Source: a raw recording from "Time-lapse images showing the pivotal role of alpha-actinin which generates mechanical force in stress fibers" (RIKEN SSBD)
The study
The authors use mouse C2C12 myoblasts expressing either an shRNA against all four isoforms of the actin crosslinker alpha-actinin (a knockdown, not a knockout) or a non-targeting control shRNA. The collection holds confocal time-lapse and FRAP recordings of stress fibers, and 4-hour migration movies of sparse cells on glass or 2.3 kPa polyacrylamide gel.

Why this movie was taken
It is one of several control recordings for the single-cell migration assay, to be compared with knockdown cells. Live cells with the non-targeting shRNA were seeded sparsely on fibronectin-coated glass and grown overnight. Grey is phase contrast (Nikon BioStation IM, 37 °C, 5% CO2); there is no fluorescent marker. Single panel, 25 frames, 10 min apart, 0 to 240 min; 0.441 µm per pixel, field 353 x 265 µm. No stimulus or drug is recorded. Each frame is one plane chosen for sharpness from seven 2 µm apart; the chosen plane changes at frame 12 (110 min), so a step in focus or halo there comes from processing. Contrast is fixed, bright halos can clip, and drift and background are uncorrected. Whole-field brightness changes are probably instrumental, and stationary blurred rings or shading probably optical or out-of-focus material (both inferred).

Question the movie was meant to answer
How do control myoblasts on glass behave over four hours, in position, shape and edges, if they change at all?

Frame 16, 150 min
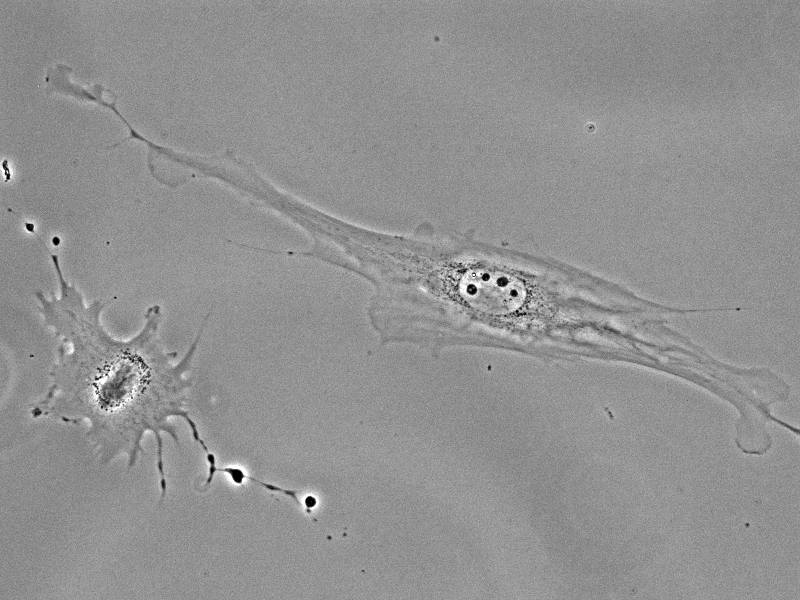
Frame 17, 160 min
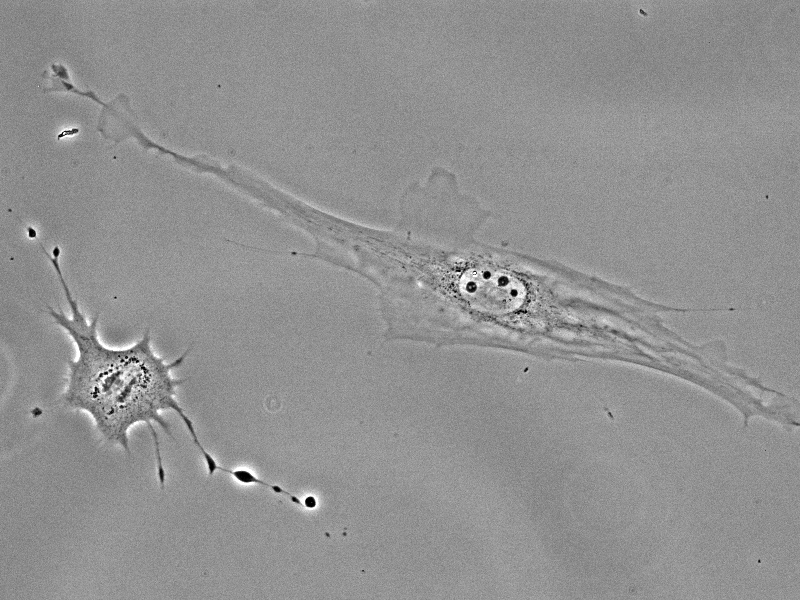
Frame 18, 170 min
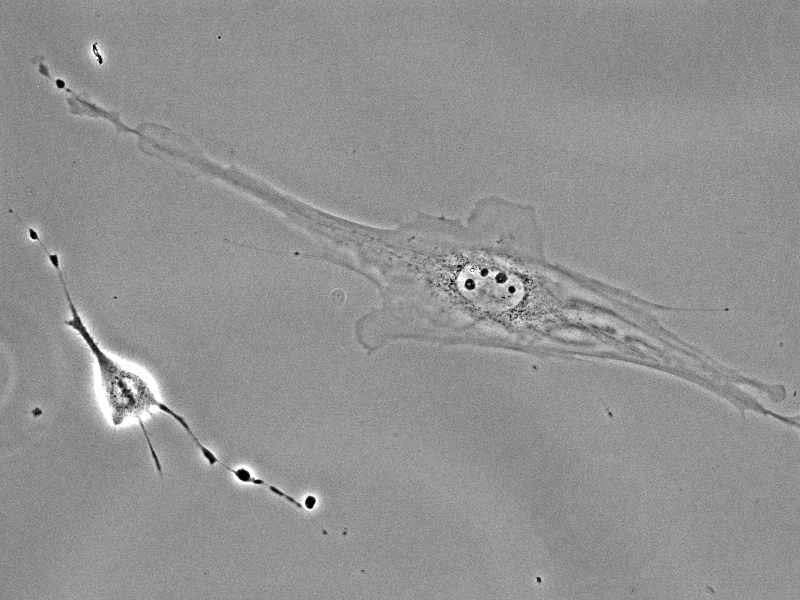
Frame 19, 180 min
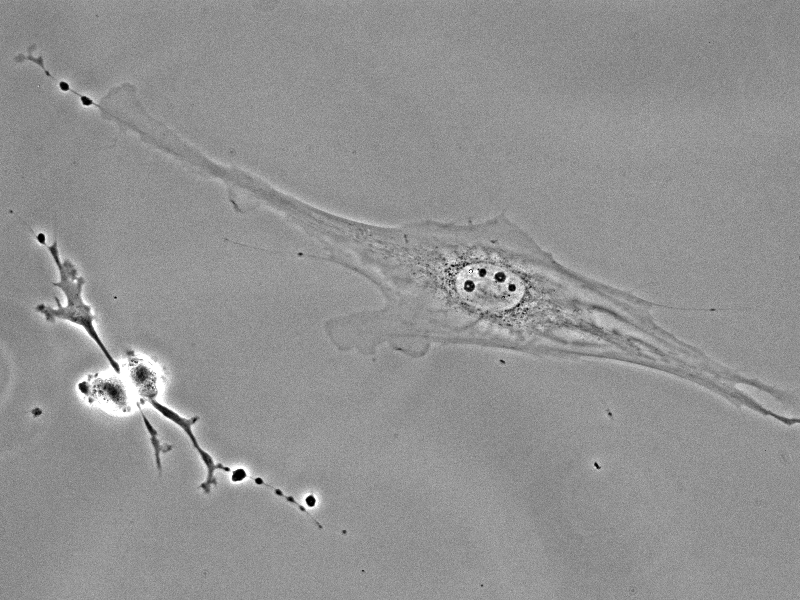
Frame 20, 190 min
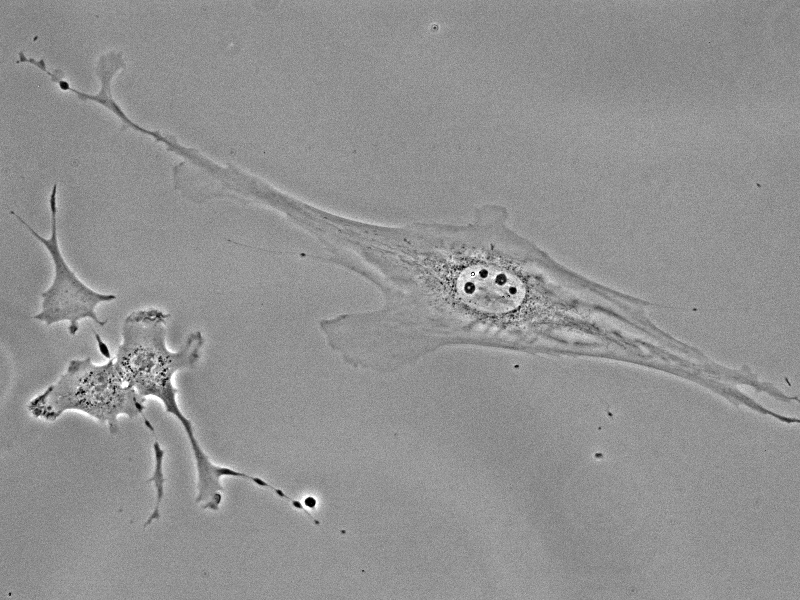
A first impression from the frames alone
The chromatin axis appears to swing away from its early orientation before anaphase, ending with the spindle pointing across the tethers. Seen: at 150 min the dark mass, and at 160 min both parallel bars, run crosswise to the line joining the two long tethers. At 170 min the single bar runs roughly along that line, and at 180 min the chromatin separates across it. If the earlier bars already lay in a plate-like plane, the spindle first pointed along the tethers and then turned by a large angle within about 10 min. Known: spindles in other cells usually align toward retraction fibers, so turning away would be unexpected. Alternative: the early mass was uncongressed chromosomes stretched along an already crosswise spindle, with no rotation. The notes describe each stage but not the change in orientation.

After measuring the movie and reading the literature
Chromosomes change axis; spindle turning is unproven
In one dividing mouse muscle precursor cell the chromosomes went from two bars lying across the cell's long tethers to a single bar lying along them within ten minutes, which could simply be chromosomes gathering at the middle of a spindle that already pointed across the tethers, but no spindle is visible to test this.

The test this claim needs, following spindle poles or reading all seven focal planes, could not be run. Whether the spindle turned is therefore undecided, and everything here rests on 1 of 1 control division.

What is seen is as the first reader described. Condensed chromatin is elongated at about 52 degrees at 150 min, forms two bars at about 42-58 degrees at 160 min, and is one narrow bar at 120-126 degrees at 170 min. At 180 min two masses have separated along about 29 degrees. The tethers run at 106-145 degrees, so division is 64-89 degrees from them. There is no drift.

A turn of the spindle follows only if the early chromatin was a plate. At 160 min it does not look like one: two files lie about 8 um apart, and they are not separated anaphase sets because one plate follows. Chromosomes flanking a forming spindle run parallel to it; gathered at its equator they are perpendicular. On that reading the spindle axis shifted by some 6-30 degrees, not 70. Chromosomes gathering on the spindle surface and then moving to the equator is described in HeLa cells, the nearest paper opened. I give this about 60 percent, as inference.

Several measurements speak against it or are neutral. The space between the bars is partly filled. The bright zone on their midline is stronger at one end. The 150-min mass sits in a granule ring of the same direction and may only report nuclear shape. In RPE-1 cells centrosomes take the shortest nuclear axis, here along the tethers, so an early turn is possible (about 20 percent). A spindle that stood upright and lay down on rounding is also possible (about 15 percent): the ends of the bar figure are pale at all nine centres tried, which disfavours a tilted ring, but one phase-contrast plane of seven can hide chromatin and cannot exclude it.

The sequence does not repeat. Neither of 2 knockdown divisions shows flanking bars, and in one of them the weak early chromatin axis did not predict the division. A halo detector that finds the rounding burst in all three dividing cells finds none in the 3 other controls, so a control repeat is not testable.

What remains is that this one cell divided across its tethers and its 160-min body axis. Adhesion geometry predicts division within 30 degrees in only 55 percent of HeLa cells, so that is ordinary. The record does not mention mitosis; the probable source paper could not be opened. What is new is one unlabelled C2C12 example of a known sequence.

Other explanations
(a) Real in-plane rotation: poles first along the tethers, then turning about 70 deg. About 20%. For: short-axis centrosomes, and nuclear and spindle rotation, are published (PMC10791920, PMC7521479). Against: two bars 8 um apart do not fit one plate between such poles at 160 min. Not excluded, above all before 160 min.
(b) Tilt: chromosomes around a near-upright spindle at 160 min that lay down during rounding. About 15%. For: a partly filled gap, and rounding happens in that interval. Against: a tilted ring in projection should be darkest at the ends of its long axis; here the ends are pale at all 9 centres tried (142-177) and the flanks dark (74-87). Phase contrast in one plane is not a true projection, so this does not exclude tilt.
(c) Optical, focus or granule artefact producing the bars. About 5%. Against: no drift, bars sharp and distinct from granules, angles robust to smoothing.

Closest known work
Nearest: PMC5832872 (opened at matched passages). HeLa chromosomes gather on the nascent spindle surface, then congress to a plate. Same: chromatin files followed by a plate. Differs: fluorescent markers, 1-min frames, no tethers. Left as new: only one unlabelled C2C12 example.
Others:
- PMC10791920 (opened): RPE-1 centrosomes on the shortest nuclear axis; the long nuclear axis diverges from the cell axis on rounding. Centrosomes imaged; supports rival (a).
- PMC7521479 (opened): spindles rotate towards the interphase long axis after envelope breakdown; in the model a strong external cue holds them perpendicular. Turning away from the long axis without such a cue would differ.
- PMC4910015 (opened): adhesion geometry predicts division within 30 deg in 55.4% of HeLa cells, so off-axis division is common.
- PMC12193269 (opened): prometaphase axis predicts orientation better than interphase axis in HeLa and NIH/3T3; the present cell is an exception.
- PMC13258745 (opened): perinuclear actomyosin pushes peripheral chromosomes inward; context.
- PMC4958339 (search opening only): spindle angles vary widely in prometaphase and metaphase in fly wing disc.

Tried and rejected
- Pooled dark-pixel PCA at 160 min: merges the two bars, 121-159 deg. Replaced by structure tensor, single-bar fits and a threshold-free trace. The trace's window was aligned at 52 deg, so it is a robustness check and not independent.
- First body mask swallowed background. The second is trusted at frame 17 only, where the outline follows the cell.
- 140-min chromatin: no stable angle.
- Knockdown prometaphase: coherence 0.17-0.31, no bars, not evidence of rotation.
- Not run: raw focal planes, pole or microtubule markers, faster sampling; none exist in the data.
- Projection and excerpting: frames are single planes, not projections or averages, but showing 1 of 7 planes can hide chromatin above or below, and so could help produce the gap or hide a tilt. It could not turn one fixed in-plane bar by 70 deg. Ten-minute sampling hides the path between the two states.

